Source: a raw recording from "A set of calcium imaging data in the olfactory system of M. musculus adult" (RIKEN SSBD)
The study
In vivo two-photon GCaMP imaging at several levels of the adult mouse olfactory system, comparing activity during nasal airflow and during odors at several dilutions.

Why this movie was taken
It is one trial of a concentration series that also includes octylamine and blank trials. The mouse is alive and tracheotomized, with artificial sniffing at one cycle per 0.6 s (inferred). The odor is 'Pna' (probably phenethylamine) at 1:8100, read from the file label. GCaMP3, brighter when calcium rises, is in mitral/tufted cells of the olfactory bulb (dendrites in glomeruli, inferred). Both panels show the same 509 x 24 µm strip, 0.66 µm per pixel, enlarged 3x. Top: fluorescence in gray, fixed contrast, lightly smoothed. Bottom: dF/F against the mean of 37-42 s, 4 µm blur: black no change, red +30%, yellow +80%, white +150% or more, blue -25%, cyan -50%. Frames are 0.106 s apart, each the mean of 3 scans, from 37.0 to 76.9 s of a 77 s recording. Odor and sniff times are unknown, so the baseline is not confirmed odor-free. Motion and bleaching are uncorrected and detector offset is not subtracted; shifts of tissue or focus can appear as dF/F changes.

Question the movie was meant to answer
Does calcium in the mitral/tufted dendrites change during a trial with this odor dilution, and if so where, when and in which direction?

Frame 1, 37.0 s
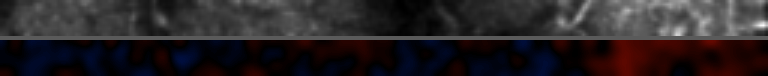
Mitral and tufted cells, the output neurons of the olfactory bulb, each send an apical dendrite into a glomerulus, where axons of sensory neurons sharing one odorant receptor excite them with glutamate. Their spikes and synaptic input let calcium into the tuft, which GCaMP3 reports with a lag of some tenths of a second. Periglomerular and granule cells inhibit them, so an odor can also lower their calcium. Because the tracheotomized mouse has its sniffs drawn artificially, airflow alone may drive these cells: in other work, olfactory sensory neurons respond to air pressure as well as odorants [PMC8007577]. The trial asks which glomeruli respond to a dilute odor, probably phenethylamine, an amine to which TAAR4 and TAAR3 glomeruli in the dorsal bulb are known to be highly sensitive [PMC6056506].

The strip seems to cross several patches of dendritic neuropil, probably different glomeruli, parted by dim gaps that may be vessels or cell-poor borders. The tufts are not all at rest: in the brightest patch, with its beaded and branching processes, calcium sits about 5% above its 37–42 s mean on average and near 10% in places, while the other patches stay within a few percent of zero. This could be one phase of a sniff-driven rhythm or a decaying earlier event; one frame cannot separate these from a focus shift.

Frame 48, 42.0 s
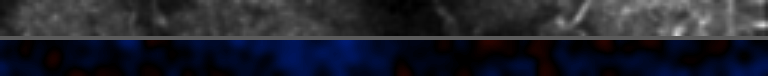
The mitral/tufted tufts show no odor response over these five seconds, but they are not idle: calcium rises and falls once every 0.60 s in every patch, matching the inferred artificial sniff. Averaged over a patch, the swing is about 6% either side of the mean in the middle-patch half toward the dim gap, 5% in the brightest patch, and 3% in the far-end patch and the other middle half. A blank trial of the same series shows the same rhythm, so airflow probably drives it without odor, as expected if sensory neurons feel each puff of air.

The order within each cycle is fixed. The far-end tufts peak about 0.1 s before the middle patch, whose two halves move together, and the brightest patch peaks about 0.15 s after it. Neighbouring patches can therefore look opposite at one instant. The elevation at 37.0 s was the falling side of one cycle, and crests of about 9% follow at 37.5 and 38.2 s. Sideways movement in step with the sniff is only about 0.1 µm, so it is unlikely to cause such broad swings, though small movement in depth cannot be excluded.

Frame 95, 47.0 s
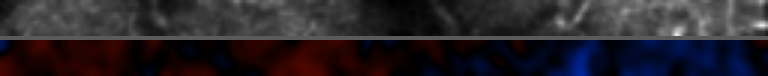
The mitral and tufted tufts still give no odor response and keep following the sniff in every patch. In the middle half toward the dim gap, calcium crests about 5% above its mean and dips 7–10% below it once per 0.60 s, one sniff after another, with crests near 42.7, 45.3 and 47.0 s among them. So regular a cycle, which a blank trial shares, supports airflow-driven input to this glomerulus.

The brightest patch follows the same rhythm with similar strength, but about 0.15 s later in the cycle. It is thus about 4% below its mean at 47.0 s, when the middle patch is at a crest, without being weakly or irregularly driven. The far-end tufts lead both. Glomeruli probably see each puff at different times because their sensory neurons lie in different parts of the nose or differ in sensitivity, and local inhibition could add to the delay. The narrow dip beside the oblique process could be slight tissue movement.

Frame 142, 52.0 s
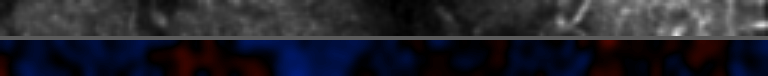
The mitral/tufted tufts still show no odor response; the sniff rhythm continues in every patch with unchanged period and order. The far-end patch leads and is about 5% up at 47.0 s, the middle patch follows about 0.1 s later, and the brightest patch comes last, low at 51.1 s and slightly raised at 47.8 and 52.0 s. Averaged over each patch the swings remain about 3–6% either side of their centre.

That centre is sinking slowly, by about 5% since the start in the brightest patch and in the middle half toward the dim gap, while the other middle half hardly changes. The two middle halves therefore separate at 49.5 and 52.0 s, one a few percent up and the other flat or low, although they swing together; they may be two glomeruli. The sinking also occurs in a blank trial, so it is not an odor effect. Bleaching or slow adaptation to the repeated airflow could cause it. Differences in airflow input or in local inhibition could set the delays between patches.

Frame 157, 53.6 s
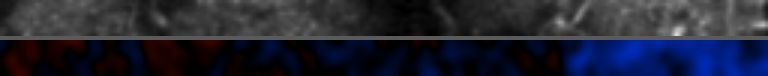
The tufts keep their sniff-locked cycle through this closely sampled stretch. The middle half toward the dim gap is low at 52.7 and 53.3 s, about 10% below its mean, and back near it at 53.0–53.1 and 53.6 s. The far-end tufts crest slightly earlier in each cycle and stay within about 5% of their mean.

The brightest patch runs about 0.15 s behind the middle patch and skips nothing: it crests at 52.7 s near its mean, dips at 52.9 s, crests again at 53.1–53.2 s about 3% below its mean, and is at its next trough, about 11% below, at 53.4–53.6 s. These crests and troughs lie lower than at the start because of the slow sinking already noted, which the blank trial shares. Nothing here calls for odor-evoked inhibition; the trough is simply the part of the sniff when sensory drive to this glomerulus lapses, on a slightly lowered baseline. Some thin processes in the patch look lower still, which may reflect fine differences between dendrites or slight displacement.

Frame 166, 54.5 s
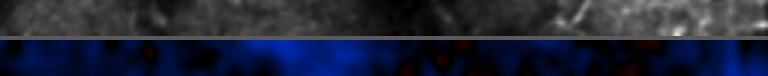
The brightest patch keeps cycling with the sniff and is not settling into odor-evoked inhibition. Its tufts crest weakly at 53.8 s, about 7% below their mean, sink to about 12% below at 54.1 s, and return to about 3% below at 54.4–54.5 s. The troughs lie about one sniff apart.

The far-end tufts lead by about 0.25 s and so run almost opposite to the brightest patch: slightly raised at 53.7 and 54.1 s, and about 5% low at 53.9 and 54.5 s. The two halves of the middle patch rise and fall together, but the half toward the dim gap swings more and from a lower level, reaching about 11% below its mean at 54.0 and 54.5 s while the other half stays within 5% of its own; this fits two glomeruli with different airflow drive.

Airflow-driven input at different delays fits. Each fall takes about 0.3 s and is small, which GCaMP3 could follow. Sniff-coupled sideways movement is only about 0.1 µm, but movement in depth may still contribute.

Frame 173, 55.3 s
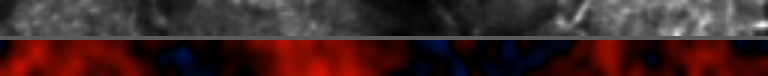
Tufts in three separate patches have just gained calcium together, which breaks the out-of-step cycling and could be the onset of an odor response. Until 55.1 s they mostly sat at or below their means: the brightest patch sank by roughly 12% at 54.7 s, about one sniff after its last trough, while the far-end tufts were near their mean. Then, in about 0.1 s, the far-end patch and the middle-patch half toward the dim gap climbed to about 15% above their means, and the brightest patch to about 8%, with parts near 15%.

The other half of the middle patch and the dim neuropil beside the oblique process stayed near baseline, again suggesting two middle glomeruli and arguing against a uniform brightness jump. The far-end and middle tufts lead the brightest patch, as they do in each sniff, so the rise probably comes with an inhalation. A shared burst of sensory input, from odor or a stronger sniff, would probably recruit several glomeruli like this. The step is steep for GCaMP3, however, and a focus shift is possible; one frame cannot show that the rise will last.

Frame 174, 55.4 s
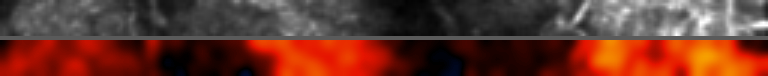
The mitral/tufted tufts are now being excited well beyond their earlier cycling, so this is probably the onset of an odor response. Within one 0.1 s frame, calcium in the brightest patch climbs from about 8% to roughly 40% above its mean, with parts near 55%, and in the middle-patch half toward the dim gap from about 16% to 35%. The earlier patch-wide swings stayed near 10%. A blank trial shows no such rise at this time.

The rise is selective: the far-end tufts reach about 18%, three times their usual sniff crest, while the other middle half and the dim neuropil beside the oblique process stay close to baseline. The fibres brighten in place, so a focus shift is now a weaker explanation, though a small contribution remains possible. A darker spot inside the brightest patch gains less, perhaps because it holds few tuft branches.

Strong, synchronous glutamate release from sensory axons, with bursts in the tufts, could produce so steep a rise. One unusually strong sniff could do the same; persistence over further cycles would favour odor.

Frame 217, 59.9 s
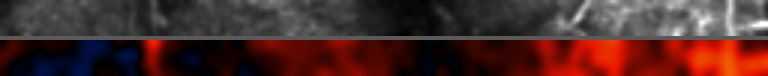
The tufts of the brightest patch stay excited for over 4 s, about seven sniffs, and fire calcium anew with each one. Averaged over the patch, calcium crests near 60% at 55.5 s and 84% at 56.0 s, and then at a lower level every 0.6 s, to about 46% by 59.6 s; the troughs sink from 53–58% to about 25% at 59.9 s. The middle-patch half toward the dim gap does the same on a smaller scale, its crests falling from 47% to 34%. A blank trial shows no rise in this window and a trial at 1:900 repeats it, so odor is the likely cause. Receptor adaptation or growing inhibition could cause the decline; in other work, habituation of bulb output after longer odor exposure mostly reflects adaptation of the sensory neurons [PMC4585128].

The brightest patch now lags the middle patch by only about 0.04 s instead of 0.15 s, so odor excites it earlier in the sniff than airflow does. A single thin process between the far-end and middle patches builds up over about 1.3 s to about 100% at its brightest, then fades with sniff ripples, probably a dendrite of one recruited mitral or tufted cell. Neuropil right beside the oblique process gains about 30%, though some may be stray light. The far-end tufts drop back within 0.8 s to small sniff cycles, so their 18% rise was a brief onset response.

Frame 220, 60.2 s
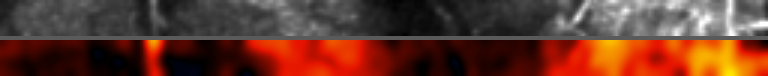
The odor-excited tufts are being driven again, so sensory input is still arriving nearly 5 s after onset. In about 0.2 s, calcium in the brightest patch climbs from about 23% to 45% above its mean, and in the middle-patch half toward the dim gap from about 12% to 30%. This is the next in an unbroken series of bursts, one per sniff, and the low values at 59.9 s were a sniff trough. The crests themselves have become lower, however: this one is about half the height of the brightest patch's largest, so the response is truly declining while it continues, probably by adaptation or growing inhibition.

The far-end tufts move first, from slightly below baseline to about 5% above it by 60.0 s, while part of the brightest patch is still sinking; this fits their earlier phase. The thin process regains about 50–60% at its brightest, but the other middle half stays near baseline. That selectivity argues against a uniform focus shift, although sniff-coupled motion may steepen the rise.

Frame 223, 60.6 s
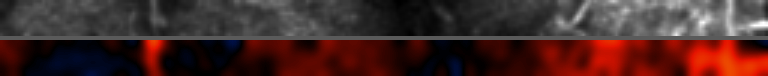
The odor-excited tufts have now gone through a full cycle of about one sniff: a trough near 59.9 s, a peak at 60.2 s and a fall by 60.6 s. Calcium in the brightest patch sinks from about 45% to 21% above its mean, and in the middle-patch half toward the dim gap from 30% to about 10%. Both end slightly below their last trough but above baseline, so excitation persists, perhaps weakening slowly.

The far-end tufts turn down first, already lower at 60.3 s and back at their mean by 60.6 s. The responding middle half follows, while the brightest patch loses most of its signal after 60.3 s. Sensory drive probably lapses between sniffs, perhaps aided by periglomerular inhibition, while calcium is cleared. Halving within 0.4 s is brisk for GCaMP3, so sniff-coupled motion may contribute. The thin process falls more gradually, to about 35–40% at its brightest, and fibres around the brightest vertical process stay highest, so decay differs between dendrites.

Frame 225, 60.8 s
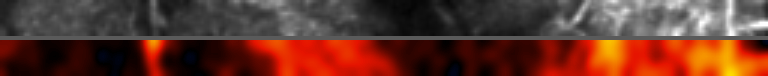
The odor-excited tufts receive their next burst of sensory drive on schedule, one sniff after the 60.2 s peak. By 60.8 s, calcium in the brightest patch climbs from about 21% to 41% above its mean, with parts near 60%, and in the middle-patch half toward the dim gap from about 10% to 30%. Both come close to their last peaks, so this cycle adds little to the slow weakening seen in the earlier crests.

The order also repeats: the far-end tufts return to just above baseline by 60.7 s and then level off, the responding middle half is already rising, and the brightest patch makes most of its gain in the last 0.1 s. Glomeruli probably receive or integrate each sniff's input at different delays. The thin process regains about 50–60% at its brightest, while the other middle half stays near baseline. Fibres brighten in place, although sniff-coupled motion could still sharpen so fast a rise.

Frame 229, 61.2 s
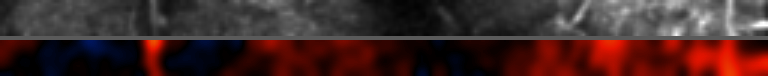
The odor-excited tufts complete a second closely sampled cycle: drive from the last sniff holds calcium up until 60.9 s, then lapses, and by 61.2 s they are back near the levels of the 60.6 s trough. The brightest patch falls from about 45% to 18% above its mean, and the middle-patch half toward the dim gap from 31% to about 9%. The brightest patch therefore still rides on a raised floor, while the middle half sinks close to its baseline each sniff, probably because its input is weaker.

The order of decline repeats too. The far-end tufts dip first, to a few percent below their mean by 61.0–61.1 s; the middle half drops most steeply around 61.1 s, and the brightest patch last. The far-end dip is no deeper than before the odor, so it needs no odor-evoked inhibition. The thin process loses only about a third of its signal where the brightest patch loses more than half, so its calcium probably clears more slowly. Sniff-coupled motion may still steepen the falls.

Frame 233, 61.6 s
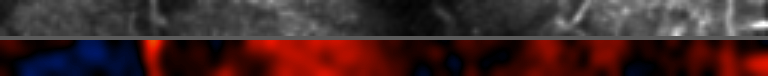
The two odor-excited glomeruli now part ways: the middle-patch half toward the dim gap takes its next sniff's drive on time, but the brightest patch largely misses it. Calcium in the responding middle half climbs from about 9% to 29% above its mean at 61.4 s, one sniff after the last burst, then eases to about 20% by 61.6 s. The brightest patch slips from 18% to 12%, pauses near 12–14% at 61.4–61.5 s, and falls to about 7%, so the raised floor I described is not stable.

Because the middle half still responds, sniffing has not stopped. A trial at 1:900 shows the same order of failure, so this is probably how the two glomeruli meet the end or thinning of the odor: the brightest one may need more odor or lose drive sooner through receptor adaptation, or local inhibition may cut it off. A local focus shift could also lower it, but would hardly recur in another trial. The thin process holds about 40–45% at its brightest. The far-end tufts barely reach baseline before dipping about 4% below it.

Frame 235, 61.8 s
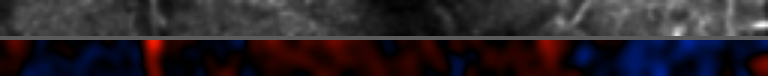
The tufts of the brightest patch have lost their odor-raised calcium: the patch falls from about 7% above its mean at 61.6 s to near it at 61.7 s, then to about 4% below by 61.8 s, its first dip below baseline since onset. Pre-odor troughs went deeper, so lapsed sensory drive plus the ordinary sniff trough could suffice; added inhibition is possible but not needed.

The responding middle half sinks from about 20% to 5%, one sniff after its 61.2 s trough and a little lower, so its floor is dropping too. Odor offset would probably affect both glomeruli, whereas adaptation or inhibition could silence one first; the next peak, due near 62.0 s, should help decide.

The thin process still holds about 30–35% at its brightest, probably because it clears calcium more slowly. The far-end tufts stay within a few percent of their mean. Fibres keep their positions, though a slight focus change could deepen the dip.

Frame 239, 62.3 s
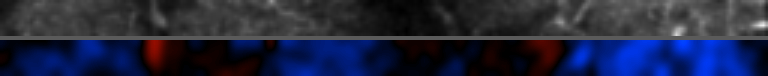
The excitation of the odor-responding glomeruli has lapsed, because the next sniff's drive, due near 62.0 s, reaches neither. Calcium in the middle half toward the dim gap slides from about 5% above its mean to 10% below, so its cycling has now failed too. The brightest patch sinks steadily, without a rebound, from about 4% to 16% below its mean. That is already lower than its deepest pre-odor troughs, near 12%, and it spreads across most of the tufts.

The far-end tufts also drift to about 7–8% low. Losses in all three patches favour a shared cause, and odor offset is the likeliest: a blank trial keeps its sniff rhythm through this time, so a pause in airflow is not part of the usual protocol. After-inhibition by periglomerular or granule cells, or sensory neurons left adapted by the odor, could then hold the tufts below their earlier level. Adaptation in one glomerulus alone is now less likely.

The thin process still holds about 20–30% at its brightest, and the other middle half stays near baseline, which argues against a uniform focus shift. Whether rhythmic swings return should separate these explanations.

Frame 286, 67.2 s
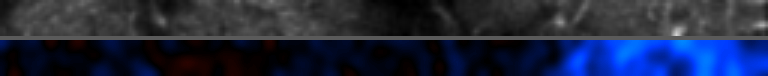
The brightest glomerulus has entered a lasting post-excitatory suppression while its neighbours return to the sniff rhythm. Its tufts settle at about 21–24% below their mean by 63 s, up to 30% in places, and stay there through 67.2 s, with their sniff swing cut from about 5% to 1%.

Airflow goes on. The middle half toward the dim gap resumes a small cycle at 62.6 s, one beat per 0.60 s, and its crests grow from about 8% below its mean to 10–14% above by 65.9–67.1 s. The other middle half cycles with it, its crests reaching 5–13%, and the far-end tufts keep their small, earlier swing around a level 2–3% low. So the lost drive is specific to the glomerulus that responded most. A trial at 1:900 repeats this and a blank trial does not, so it follows the odor. Adapted sensory neurons or sustained periglomerular inhibition could explain it; in other work, suppressed mitral and tufted tufts often also receive less glutamate than at rest [PMC8059884]. Fibres shift by less than about 0.5 µm, and a focus shift would not recur only with this odor.

The thin process stays slightly raised until about 64 s and is near baseline by 64.8 s, so its excess calcium clears last.

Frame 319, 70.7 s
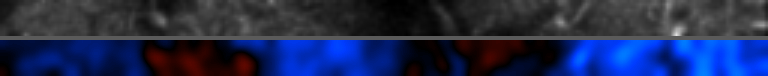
The sniff rhythm stops in every patch at once, so the artificial airflow has probably been switched off. Until 70.0 s the middle half toward the dim gap swings every 0.60 s between about 4% below and 13% above its mean, its neighbour and the far-end tufts cycle with it, and the brightest patch, still 17–24% low, shows only a faint return of rhythm. After the crest at 69.8–69.9 s no further crest comes: the middle half slides to about 19% below its mean by 70.7 s, the far-end tufts to 8% below, and the brightest patch settles at 24% below.

A blank trial and the other odor trials of the series lose their rhythm and drop in the same patches within about half a second of this time, so neither the odor nor a chance tissue shift explains it. The part of each tuft's calcium that airflow had maintained is therefore now missing. The middle half toward the dim gap depended on it strongly, and the brightest glomerulus had already lost most of it after the odor. The other middle half stays slightly above its mean, and neuropil beside the oblique process begins to rise by a few percent, so these do not need airflow to stay active.

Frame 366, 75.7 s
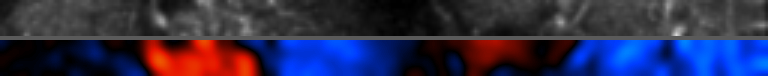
With the sniff rhythm gone, the middle glomerulus nearer the far end, almost silent during the odor response, becomes steadily active, while its neighbour toward the dim gap and the brightest patch stay low and flat. Calcium in its tufts climbs from about 5% above its mean at 70.7 s to about 35% at 73.2 s, then stays near 20–35% without a 0.6 s rhythm. The neighbour sits about 20–22% low and the brightest patch about 23% low.

The far-end tufts sink to about 10% below their mean until 72.4 s and recover to about 5% above it by 75 s; neuropil beside the oblique process rises by about 10%, and the thin process by 20–30%. A blank trial also shows this pattern, though the middle glomerulus rises later there and by only about 10%, so a delayed odor response is not needed, but the odor may enlarge the rise. Stopping the airflow may remove lateral inhibition that the driven glomeruli had imposed through periglomerular circuits, or let the cells' own slow activity emerge; both are guesses. Fibres in the rising half stand out because the tissue around them changed; they move less than about 0.5 µm and the dim gap itself does not change, so a focus shift is unlikely to be the main cause.

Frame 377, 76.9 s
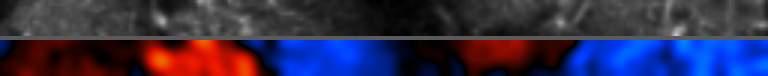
The two low glomeruli stay silent to the end of the recording: over two sniff periods calcium in the brightest patch stays about 23–24% below its mean and in the middle half toward the dim gap about 21–22% below, with swings of 1% or less in either. A static focus shift would lower their level but not by itself abolish their rhythm, and a blank trial ends in the same state, so lost airflow drive is the likely reason.

The active middle glomerulus keeps its calcium about 18–29% up, dipping near 76.1 s and peaking near 76.6 s. The far-end tufts wander between about 2% below and 6% above their mean. These slow changes do not follow a 0.6 s beat and are probably spontaneous.

Overall, three things happened to these tufts. Sniffed air alone drove small, regular cycles in every patch. An odor, very probably the labelled one, then added strong sniff-locked excitation in two glomeruli and left the stronger responder suppressed. Finally the rhythm ceased, calcium fell where airflow had kept it up, and another glomerulus became active; since the blank trial does this too, the last change mostly reflects the end of sniffing.

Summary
Mitral and tufted cells extend apical dendrites into glomeruli, where sensory axons excite them with glutamate. GCaMP3 reports the resulting calcium, and periglomerular and granule cells can restrain it. From 37 to 55 s, the tufts followed a regular 0.60 s rhythm in every patch, about 3–6% either side of the mean, in a fixed order: far-end patch first, middle patch 0.1 s later, brightest patch another 0.15 s later. A blank trial shows the same, so airflow drives it. At 55.3–55.4 s, the brightest patch and the middle-patch half toward the dim gap rose sharply, averaging 84% and 47% above their means at 56.0 s. Excitation lasted about 6 s with one burst per sniff and slowly falling crests, and lapsed at 61.2–62.3 s. The brightest patch then stayed about 21–24% low, nearly without rhythm, while the other patches went on cycling. At about 70.2 s the rhythm stopped everywhere; the responding middle half fell to about 20% low, and its neighbour rose by 20–35% from 71 s on. The blank trial also shows the stop and, more weakly, the rise, so these mark the end of sniffing, not the odor.

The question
Yes: calcium rises in two patches, probably separate glomeruli, from 55.3 s to about 61.7 s. The frames at 55.4, 56.0, 60.2 and 60.8 s show this best. The far-end tufts give only a brief 18% onset response and the other middle half changes little, so the response is selective. A blank trial shows no rise in that window, a trial at 1:900 repeats it, and octylamine trials give a different pattern from the same onset time, so odor is very probably the cause, although the stimulus record itself is missing and each condition was checked in one trial. A decrease follows in the brightest patch from 61.8 s, also repeated at 1:900 and absent from the blank before 70 s. The changes after 70.2 s should not be counted as odor responses. Sideways movement stayed below about 0.5 µm; movement in depth was not measured.

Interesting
1. The brightest patch lags the middle patch by 0.15 s in clean air but by only 0.04 s during odor, again in the 1:900 trial. Odor may excite this glomerulus earlier in the sniff than airflow does. Confidence in the shift is high, in its cause moderate, because a stronger input could also simply rise faster. Record sniff pressure, image sensory axons and vary dilution.

2. After the odor, the brightest glomerulus lost its airflow rhythm and sank to nearly the level it reaches when sniffing stops. Adapted sensory neurons or sustained inhibition could do this; in other work suppression of these tufts often accompanies reduced glutamate input [PMC8059884]. Confidence in the suppression is high, in its cause low. Image glutamate release at the tufts and block GABA receptors locally.

3. When the rhythm stopped, a glomerulus that the odor had hardly touched became active, in the blank trial too but more weakly. Release from lateral inhibition is possible; a change in the animal's state or slow chemical input in still air is another. Confidence in the rise is high, in its cause low. Stop and restart the airflow repeatedly, without odor, with a calcium-insensitive fluorophore imaged alongside.

